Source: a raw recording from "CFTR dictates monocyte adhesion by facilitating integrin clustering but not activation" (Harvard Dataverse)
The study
The authors ask how the chloride channel CFTR, mutated in cystic fibrosis, affects monocyte adhesion and the integrins involved. The flow-chamber collection covers three experiment days, with or without the chemokine CCL2 and with 0, 10 or 50 µM CFTR inhibitor.

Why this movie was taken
It is one of several fields recorded without CCL2 (inferred from the folder label) and with 50 µM CFTR inhibitor; compound and treatment timing are not recorded. 'Rolling' names the assay, not what each cell does. The source of the monocytes is not recorded; other folders use human blood monocytes. The paper describes a chamber coated with P-selectin and ICAM-1. Single greyscale transmitted-light view with DIC-like relief; no fluorescence, so integrins cannot be seen. Dark bands at top or bottom appear to be channel walls. 512 x 512 px, about 0.97 µm per pixel (inferred). 200 frames, 0.3 s apart, 0 to 59.7 s; every third raw frame, fixed contrast, no registration. Shear stress, flow direction in this file and time since perfusion began are unknown; most recordings in the study run right to left. Cell density differs between fields.

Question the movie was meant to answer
How do monocytes treated with CFTR inhibitor, without CCL2, move along or attach to the coated surface under flow?

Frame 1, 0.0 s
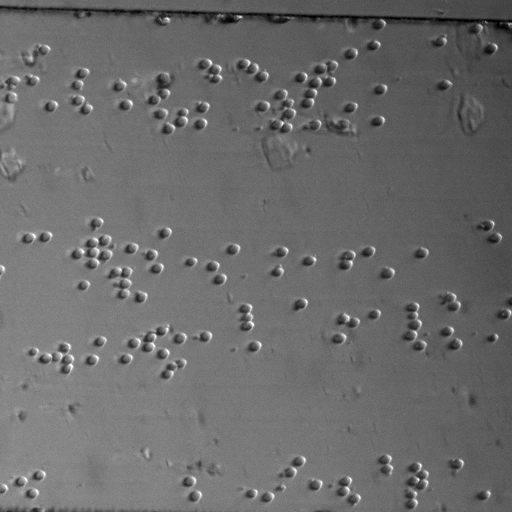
Monocytes are held at, or travelling just above, an artificial vessel wall coated with P-selectin and ICAM-1. In known leukocyte biology, PSGL-1 on microvilli catches P-selectin through bonds that form and break within fractions of a second to seconds. Flow peels bonds off at the rear while new ones form at the front, so the cell rolls. Firm arrest needs integrins, LFA-1 or Mac-1, to shift to states that bind ICAM-1 tightly, normally on a chemokine signal. CCL2 is absent here, so the experiment probes whether monocytes with inhibited CFTR keep rolling, let go, or stop without that signal.

Well over a hundred cells are already on or near the coated surface, so capture probably began before recording. Nearly all are round, compact and about 10–12 µm across, without the flattened, dark outline of spreading cells; that fits rolling or early arrest, which one frame cannot separate. They lie in bands along the channel with nearly empty lanes between, perhaps from patchy coating or uneven delivery. Many touch in short chains and clusters, as when bound cells catch passing ones through PSGL-1 and L-selectin, though crowding could do the same. A few carry small attached particles, possibly platelets.

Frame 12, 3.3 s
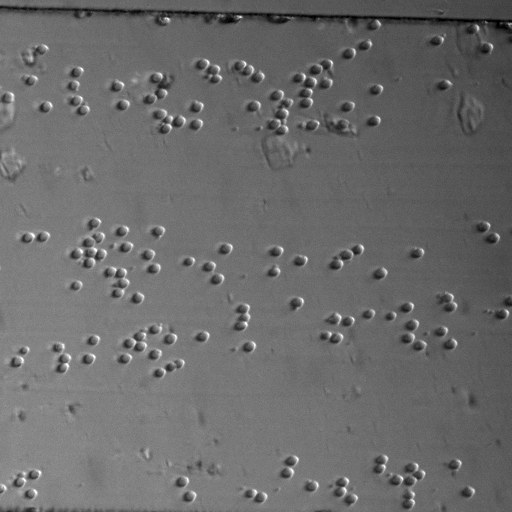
Most of these monocytes are rolling, which settles the ambiguity of the first frame. Fixed marks on the surface stay put, while most cells shift the same way, roughly 2–8 µm in 3.3 s, or about 1–2 µm/s. Such slow movement implies nearly continuous bonding, probably PSGL-1 on P-selectin, possibly slowed further by short-lived integrin–ICAM-1 bonds. A few cells barely move, including a lone one near the channel wall, but this interval cannot tell pausing from firm arrest. None has spread.

Bonding sometimes fails briefly. In the downstream group, two neighbours jump some 20–30 µm within 0.6 s, then resume slow rolling beside a small cell that hardly shifted; one is gone from the field soon after, probably carried over its edge. Another monocyte arrives beside a slow roller, then moves about 25 µm past it in 0.6 s. Another leaves a chain of five, so at least some contacts between cells are loose.

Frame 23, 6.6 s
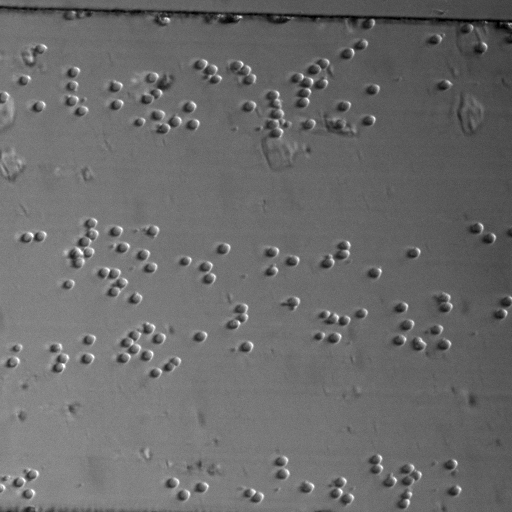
The monocytes keep rolling, and differences in their speed are reshaping the clusters. Most advance about 2–7 µm in 3.3 s. A few in mid-channel and near the opposite wall cover 10–13 µm, probably because fewer bonds hold them. The lone cell upstream near the far wall has still not visibly moved. It may be integrin-anchored, but a long selectin pause is not excluded.

Unequal braking brings cells together: in one group, faster rollers close up behind slower ones and line up across the flow, and in a trio the rear cell catches up and shifts sideways around its neighbour. This suggests crowding alone can make some clusters. A small cell slips out of another cluster, travelling about 17 µm in roughly 1 s before slowing, so its cell–cell contact was weak.

Capture also continues. A new monocyte appears beside a pair in the band near the opposite wall and is soon rolling slowly. No cell visibly spreads.

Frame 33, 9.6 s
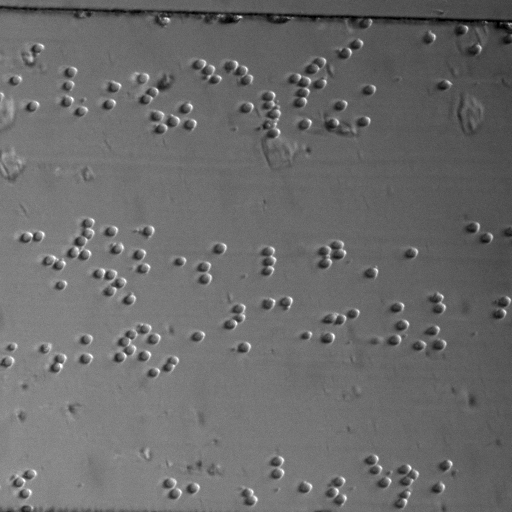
The monocytes are still mostly rolling at 1–2 µm/s, and capture, slipping and detachment are all occurring in parallel. In the mid-channel band, one cell creeps until about 8.1 s, then skips roughly 20 µm within 0.6 s and slows in the gap between two slow rollers. Its last selectin bonds probably failed together, and new bonds or contact with its neighbours braked it.

Farther downstream, two overlapping monocytes separate; one moves ahead with a neighbour, leaving the rest of the chain behind, so this contact is also weak. New monocytes appear beside a group of three and beside a particle-carrying cell by 8.1 s. Both stay, which fits capture assisted by bound cells, though direct tethering is possible. A small cell in the far-wall band vanishes by 7.2 s, probably released.

The lone upstream cell has now held for 9.6 s. That strengthens the case for integrin arrest without proving it; it remains round, and arrest is clearly not general.

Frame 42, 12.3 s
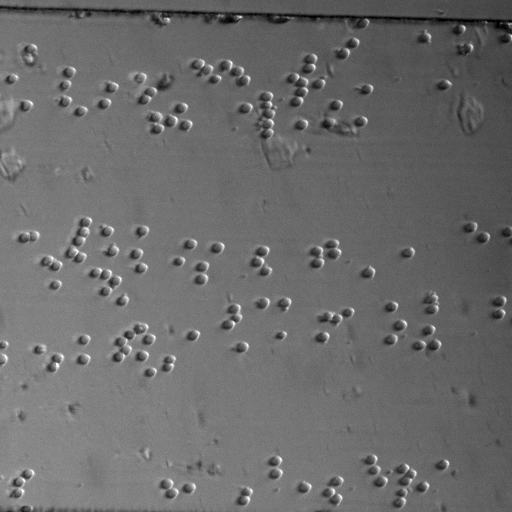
The monocytes are still rolling at about 1–2 µm/s, and one carries marks that suggest it turns as it goes. On a particle-bearing mid-channel cell, the string of particles on the leading edge shortens from 9.6 s and is hidden by 11.7 s, while a second particle on its flank works forward as the cell advances about 5 µm. That fits a cell turning over short-lived bonds rather than sliding, although loosely held particles could swing in the same way.

Bound cells also briefly hold passing ones. A cell in near-free flow at 9.6 s meets a slow roller by 9.9 s, edges around it, and is gone by 11.1 s. Probably the same cell then touches the next roller downstream at 11.7 s and leaves by 12.0 s, so these contacts brake without holding. Another new cell stays, rolling beside a neighbour from 9.9 s.

Bonding varies between cells: a small one covers about 25 µm in uneven steps, and the middle cell of a three-cell chain pulls ahead. The lone upstream cell stays put at 12.3 s; no cell visibly spreads.

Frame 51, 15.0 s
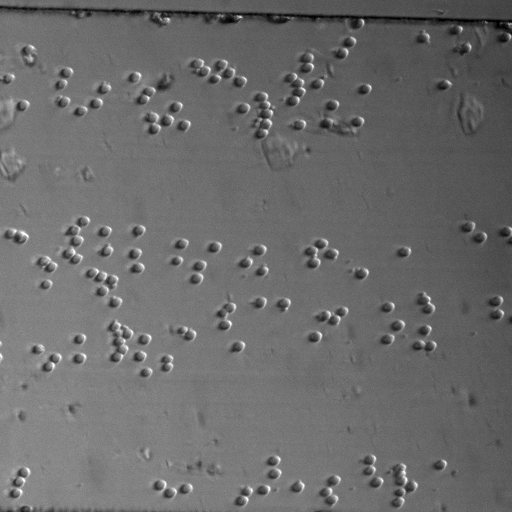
The monocytes are still rolling slowly, but one small cell shows how wide the range of bonding is. It creeps in mid-channel until 14.4 s. By 15.0 s it has gone, and what is probably the same cell sits about 85 µm downstream, against the downstream side of a slow roller. At roughly 150 µm/s or more it must have been almost unbound, so it seems to have lost its last selectin tethers and been recaptured, perhaps with its neighbour's help.

Contacts between cells also act as pivots. In a dense downstream cluster, one monocyte edges over the foremost cells, then swings about 12 µm around its neighbour between 14.1 and 14.4 s. In a chain of three, the middle cell squeezes between its partners to the downstream side. Near the opposite wall, a new arrival touches a slow roller at 13.2 s, is ahead of it by 13.8 s, and then rolls slowly on its own bonds.

The lone upstream cell still holds at 15.0 s. No cell visibly spreads.

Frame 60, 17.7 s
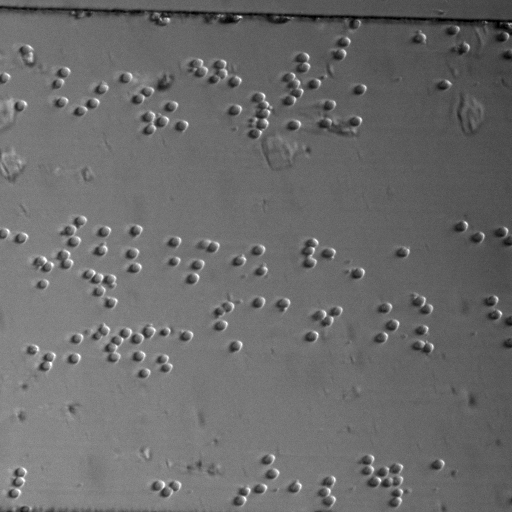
The monocytes keep rolling, mostly at 1–2 µm/s, while brief skips and recapture add cells to the downstream groups. Near the dense downstream cluster, what look like an arriving monocyte and a small cell have passed the slow roller of a mid-channel pair by 16.2 s. The leading one covers about 15 µm in the last 0.3 s, then slows to roughly 5 µm/s just upstream of the cluster. So sharp a drop suggests new selectin bonds, perhaps helped by contact with bound cells; overlap makes their identities uncertain.

Near the opposite wall, a crowded chain loosens. Apparently, one cell slips about 18 µm forward and others shift beside it, bridging the gap to a group ahead. Clusters can therefore merge simply because cells lose bonds at different times.

At 17.7 s a blurred monocyte overlaps a mid-channel roller, still moving; whether contact will hold it is not yet clear. The lone upstream cell holds throughout, consistent with integrin anchoring; no cell visibly spreads.

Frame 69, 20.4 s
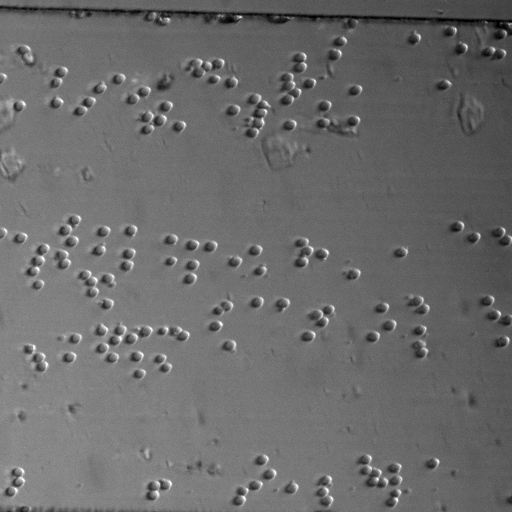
Capture dominates this interval: flowing monocytes are braked beside bound ones and then roll on their own adhesions. The blurred monocyte that overlapped a mid-channel roller at 17.7 s is sharp just downstream of it by 18.0 s, and then advances at under 2 µm/s. Another appears by a mid-channel pair at 19.2 s and slows at the edge of the group downstream. A third sits against a chain's rear cell at 20.4 s. These placements fit help from bound cells, though direct tethering to P-selectin is possible.

Loose contacts keep rearranging groups: near the opposite wall, one of a trio moves about 13 µm and slips alongside the front cell; elsewhere the rear cell of a pair swings to its neighbour's side.

Most cells still creep, but a few besides the lone upstream cell, including two mid-channel neighbours, moved less than 1 µm in 2.7 s. These may be selectin pauses or early integrin holding. No cell visibly spreads.

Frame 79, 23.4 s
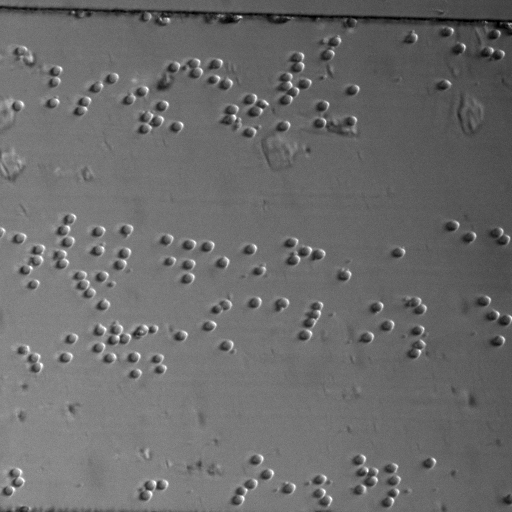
The monocytes are still mostly creeping, but several weakly bound ones now roll out of their clusters without fully letting go. In the far-wall band, one cell squeezes between two slower rollers, emerges on their downstream side by 21.9 s and travels about 30 µm in all. It averages about 10 µm/s but unevenly: roughly 12 µm into the gap in 0.6 s, then slowly while squeezed, then another quick step out before settling to about 6 µm/s. Contact with its neighbours, as well as renewed selectin bonds, probably brakes it.

Nearby, a particle-carrying monocyte leaves a crowded column and advances roughly 28 µm, settling beside a slow roller. Its particles shift from front to rear, as rotation would produce, although the cell may have rolled around a loosely attached clump.

In mid-channel, two monocytes gain about 12 µm while a third moves about 1 µm, turning the group into a line across the flow. Farther downstream, two small cells leave a slower neighbour and close onto those ahead.

I see no clear new capture. The lone upstream cell holds at 23.4 s, and no cell visibly spreads.

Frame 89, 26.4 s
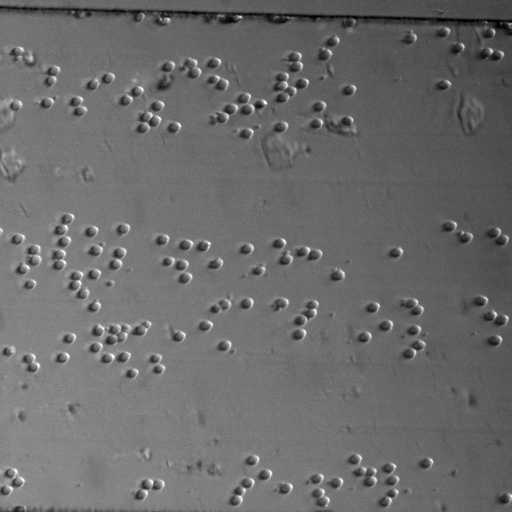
The monocytes keep creeping on renewing bonds, and unequal braking drives most of the change. In mid-channel, one cell advances about 12 µm and leaves a group whose other members move 3–7 µm. Near the downstream edge, another pulls about 14 µm ahead of its trio. Near the opposite wall, a cell appears to leave a crowded group and travel roughly 23 µm, slowing beside the trio downstream: another brief bond failure followed by rebraking, rather than release.

In the far-wall band, the particle-carrying monocyte's clump swings from its rear to its front by 24.9 s while the cell advances only a few micrometres. A half-turn of rolling without slip would need about 17 µm, so the clump probably swings on a loose attachment, and its earlier shift is weak evidence for cell rotation.

The lone upstream cell still holds at 26.4 s. No cell visibly spreads, so I see no general shift to firm adhesion.

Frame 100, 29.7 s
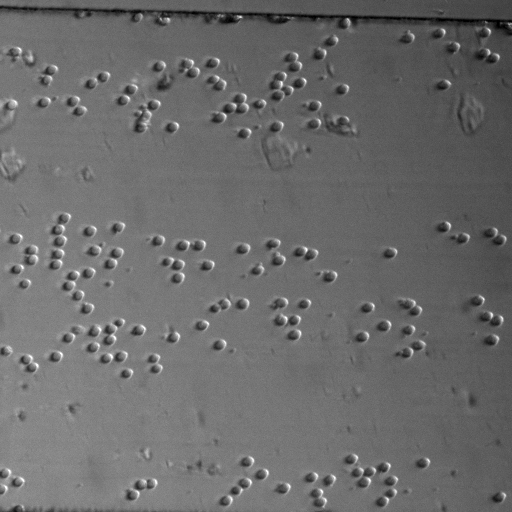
The monocytes remain in slow selectin-type rolling, and uneven bonding lets some roll past others without immediately escaping. In mid-channel, the rear cell of a group apparently passes over or around its neighbour: a blurred cell overlaps the pair at 27.6 s, and by 28.2 s two sharp cells sit side by side along the flow, the new leader then creeping. This probably reflects brief bond loss followed by fresh tethering to P-selectin.

A small cell swings around a slow partner at the dense downstream cluster by 28.2 s, then covers about 26 µm overall to reach the next cells, at an average of 8 µm/s. The cluster itself loosens: one cell emerges blurred on its downstream side, and another is unaccounted for, probably released or hidden by overlap. Near the opposite wall, the front cell of a chain moves about 10 µm while its followers gain 3–4 µm.

The lone upstream cell still holds at 29.7 s, and no cell visibly spreads, so prolonged holding remains rare halfway through the recording.

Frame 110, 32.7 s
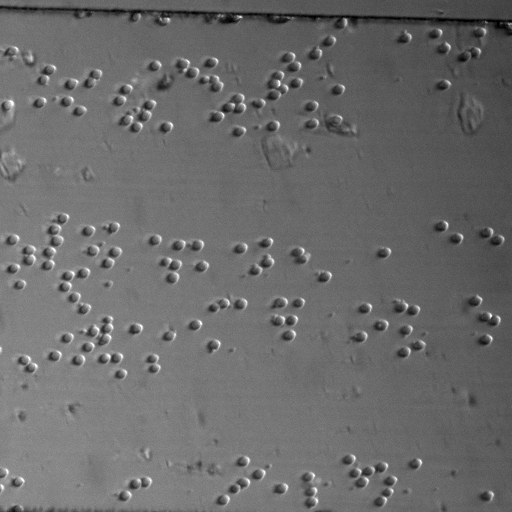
Capture and release now run side by side among monocytes that otherwise keep rolling slowly. In the far-wall band, a passing cell blurred over a particle-bearing column at 29.7 s is sharp on its downstream side by 30.3 s and then creeps. Two more arrivals stay: one blurs past a far-wall pair at 31.5 s and is sharp just ahead of it by 31.8 s, and another lands just downstream of a roller near the dense cluster at 31.5–31.8 s. These placements fit braking by bound cells before P-selectin tethering, though direct tethering is possible.

A fourth arrival shows that such contact can brake without pushing the bound cells loose. A small cell about 18 µm upstream of a far-wall pair at 32.1 s has apparently crossed it by 32.4 s and slowed against its downstream side by 32.7 s, while the pair stays where it was.

Near the opposite wall, one of four clustered cells blurs at 32.7 s among its neighbours, so its bonds have probably just failed. The blurred cell that emerged from the dense cluster is gone by 30.3 s, probably released. The lone upstream cell still holds at 32.7 s; no cell visibly spreads.

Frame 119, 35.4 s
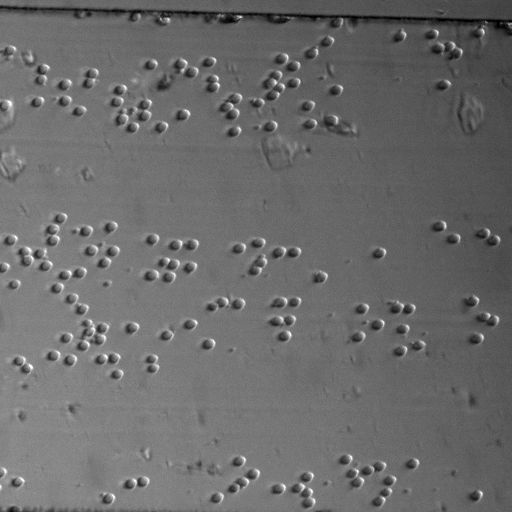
The monocytes keep rolling slowly, and bonds that fail are mostly re-formed within about a second. Near the opposite wall, the clustered cell that blurred at 32.7 s is sharp on its neighbours' downstream side by 33.0 s. In mid-channel, the rear cell of a pair slips around its partner between 32.4 and 33.6 s and then pulls slightly ahead. Neither group gains or loses a cell, so these are changes of place, not captures. One capture is clear: a passing cell blurs over a member of a mid-channel group at 34.2 s and is sharp just downstream of it by 34.5 s. That fits contact braking that gives PSGL-1 time to bind P-selectin, though direct tethering remains possible.

The small far-wall cell braked behind a pair at 32.7 s is not held. It moves about 8 µm farther by 33.0 s, lies some 50 µm downstream against another roller at 33.6 s, and is gone by 33.9 s. Nearby, one cell leaves a cluster, skipping about 26 µm between 34.8 and 35.1 s, probably after its last tethers failed.

The lone upstream cell still holds; no cell visibly spreads.

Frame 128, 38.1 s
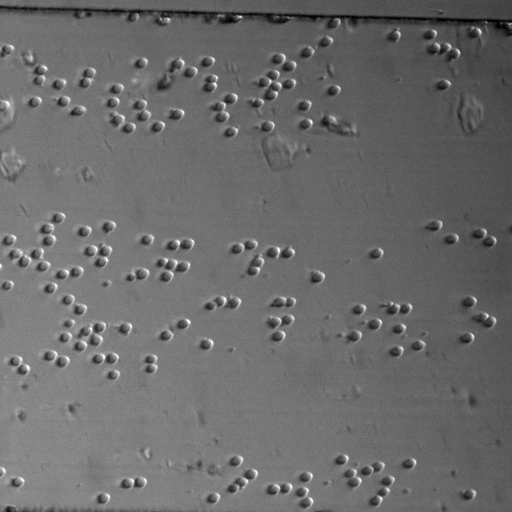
The monocytes keep rolling at about 1–2 µm/s, and bound cells continue to catch what flows past. In mid-channel, a small, dark cell or large particle appears on the downstream side of a roller by 37.8 s and is still there at 38.1 s. A passing cell apparently touched a roller upstream in the same lane at 36.6 s; it could be the same object, but I cannot link them.

Attached particles are held loosely too. One on the leading edge of a mid-channel cell is gone by 36.3 s; a similar one then overlaps the next monocyte downstream, clings to its leading side until about 37.2 s and is gone by 37.8 s, probably after letting go twice.

Uneven bonding still reshapes groups: a small cell leaves the dense cluster, gaining about 17 µm, and near the opposite wall one moves about 12 µm to join the cell ahead. The lone upstream cell holds; none visibly spreads.

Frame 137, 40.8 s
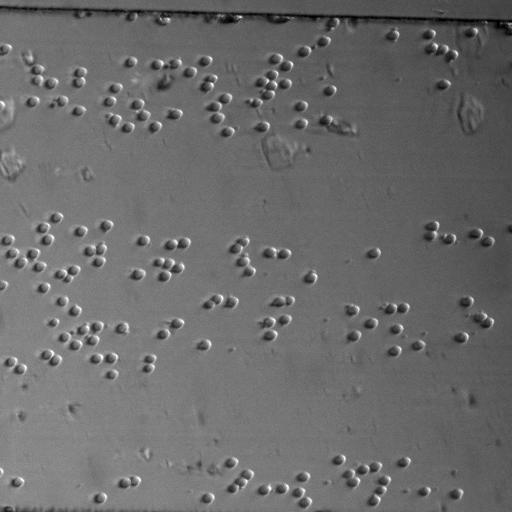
The monocytes keep rolling slowly, and temporary arrests continue to fail and re-form. The small dark cell or large particle I saw beside a mid-channel roller stays until 38.4 s. By 39.0 s, what is probably the same object sits about 45 µm downstream, against the rear of a pair. It holds there until at least 39.9 s and has tucked in beside the two by 40.8 s, so contact probably slows it long enough for new bonds to form.

In the far-wall band, a clump clings to the downstream side of a nearly stationary monocyte from 38.4 to 39.9 s, then leaves. A similar clump is on the next cell downstream at 40.8 s, a likely hand-over.

New cells appear between 40.2 and 40.8 s just downstream of a particle-bearing far-wall cell and beside an upstream mid-channel roller; whether they stay is unknown. In a mid-channel pair, the rear cell advances about 14 µm past its partner. The lone upstream cell still holds; none visibly spreads.

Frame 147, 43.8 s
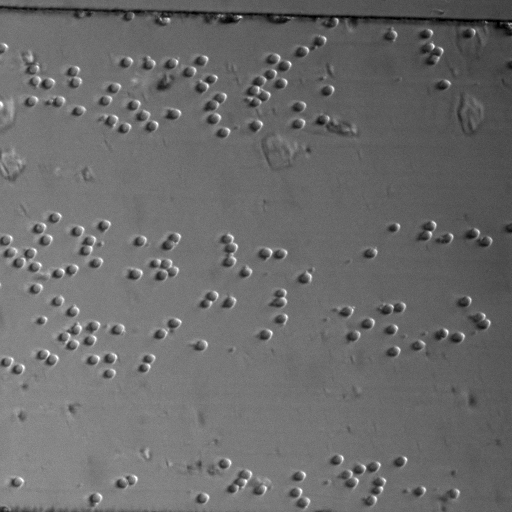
The monocytes are still mostly rolling slowly, and one new capture suggests that a bound neighbour need give no more than a brief touch. A small cell appears in mid-channel at 41.7 s, some 20 µm downstream of the nearest pair, still blurred with a faint trail back toward that pair, and creeps alone from 42.0 s. It probably brushed the pair in passing, but bonds to P-selectin then held it without a neighbour. Another arrives against a roller by 43.2 s and by 43.8 s is about 15 µm centre to centre ahead, now rolling on its own bonds.

Elsewhere bonds fail: one monocyte leaves a mid-channel cluster by 41.4 s, probably released. Near the opposite wall, a cell advances onto its downstream neighbour and is blurred at 43.8 s, perhaps lifted over it. In another group, two cells gain about 14 µm while their companions move 3–5 µm, leaving three lined up across the flow.

A far-wall cell's particle moves to the next cell by 43.2 s, supporting hand-over of loose clumps. The lone upstream cell still holds; none visibly spreads.

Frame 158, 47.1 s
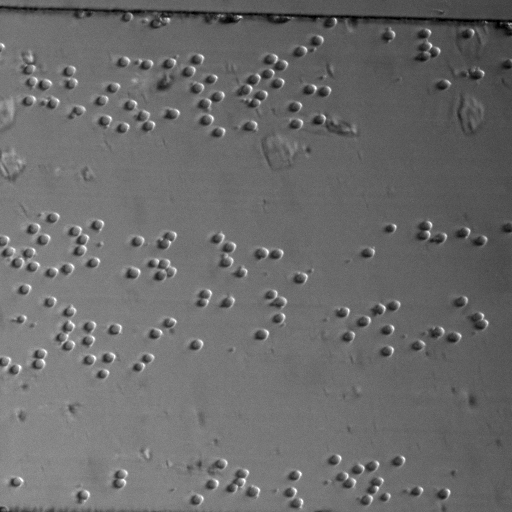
The monocytes keep creeping, and one crosses its neighbours in two hops without being lost. Near the opposite wall, the cell blurred over a neighbour at 43.8 s is sharp just ahead of it by 44.1 s and holds there, against the next chain, until 44.7 s. It blurs over that chain at 45.0 s and is sharp on its downstream side by 45.6 s. It moves about 45 µm in all between 43.5 and 45.9 s, and contact with fresh selectin bonds probably ends each hop.

Capture continues. A particle-carrying monocyte appears upstream near the far wall between 43.8 and 44.1 s and creeps with no cell touching it, which fits direct tethering, though it may first have brushed a cell some 30 µm upstream. In the far-wall band, another appears just ahead of a roller between 46.8 and 47.1 s; whether it stays is unknown.

A small mid-channel cell creeps until 46.2 s, then skips about 8 µm in 0.6 s. Rear cells of two pairs swing alongside their partners, so contacts still pivot. The lone upstream cell holds; none visibly spreads.

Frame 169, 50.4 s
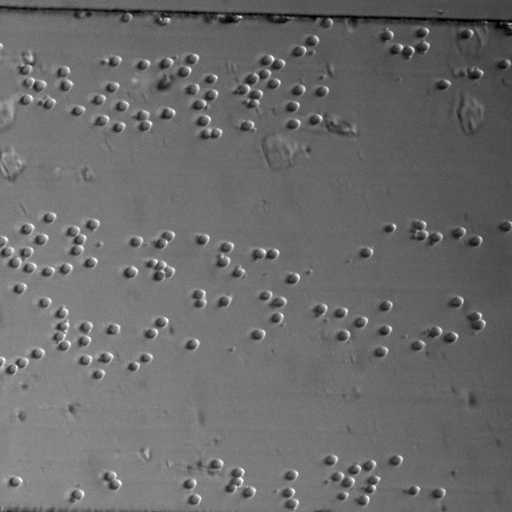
The monocytes keep rolling slowly, and this interval's main change is weakly held cells breaking away and re-engaging beside the next ones. In mid-channel, a particle-carrying cell covers about 55 µm, most of it by 48.6 s, passes a slower roller and then creeps just ahead of it; its selectin bonds probably failed together, then re-formed with help from that contact. Two members of an upstream far-wall cluster each move about 25 µm, mainly between 49.2 and 49.8 s, ending near the next cell downstream. Their matched skip suggests a shared disturbance, perhaps one pushing the other. Near the opposite wall, a small cell gains about 40 µm and passes a slow roller.

A small downstream mid-channel cell creeps to the field's edge and is gone by 50.4 s. In the far-wall band, a new arrival touches a roller at 50.4 s; whether it stays is unknown. The likely arrival at 47.1 s has stayed, rolling about 11 µm.

The lone upstream cell still holds; none visibly spreads.

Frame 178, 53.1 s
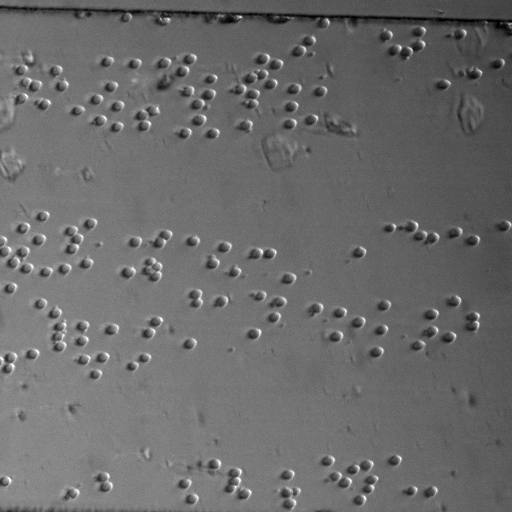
The monocytes keep rolling slowly, and one capture now shows its stages. In an upstream mid-channel group, a new cell sits against the downstream side of a pair at 51.0 s, is about 27 µm ahead by 51.3 s, and then creeps alone. Contact probably braked it first, for less than about 0.6 s; when that failed, fresh PSGL-1 bonds to P-selectin caught it.

Bond loss has two outcomes elsewhere. In the far-wall band, the front cell of a pair jumps about 11 µm between 51.0 and 51.3 s, then slows with no neighbour ahead, so surface bonds alone can brake a skip. Near the opposite wall, what appears to be one small cell slips about 45 µm and stops beside a slow roller.

In a mid-channel cluster, the rear cell blurs at 52.8 s and a cell appears on the downstream side by 53.1 s, apparently having passed over its neighbours. The lone upstream cell still holds; none visibly spreads.

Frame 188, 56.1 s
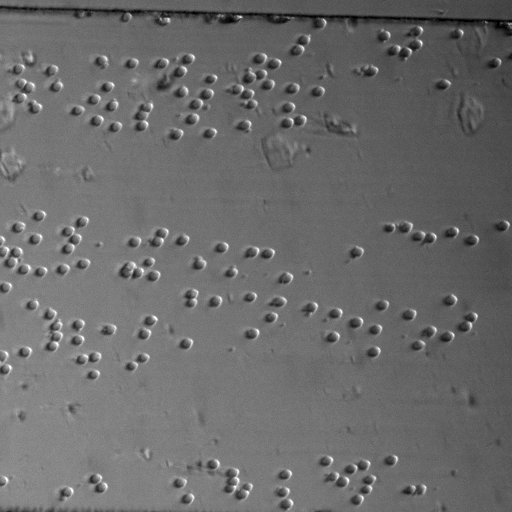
Most monocytes keep rolling slowly, but one shows that even a cell that has rolled steadily for many seconds can break loose. Upstream near the far wall, a particle-carrying monocyte creeps at about 1 µm/s until 55.8 s. By 56.1 s it is missing, and a similar particle-bearing cell sits nearly 100 µm downstream with no cell touching it. If they are the same cell, it covered that distance within 0.3 s, at roughly 300 µm/s or more, so it was almost unbound. Whether it has been recaptured is not yet clear.

Inside a mid-channel cluster, a rear cell apparently passes over or between its partners, gaining about 17 µm between 54.0 and 54.6 s. It is then braked against a slow roller and partly overlaps it by 56.1 s, so crowding slows this cell as the group stretches out. Near the opposite wall, a small cell apparently slips about 45 µm to join a chain.

The lone upstream cell still holds, and none visibly spreads.

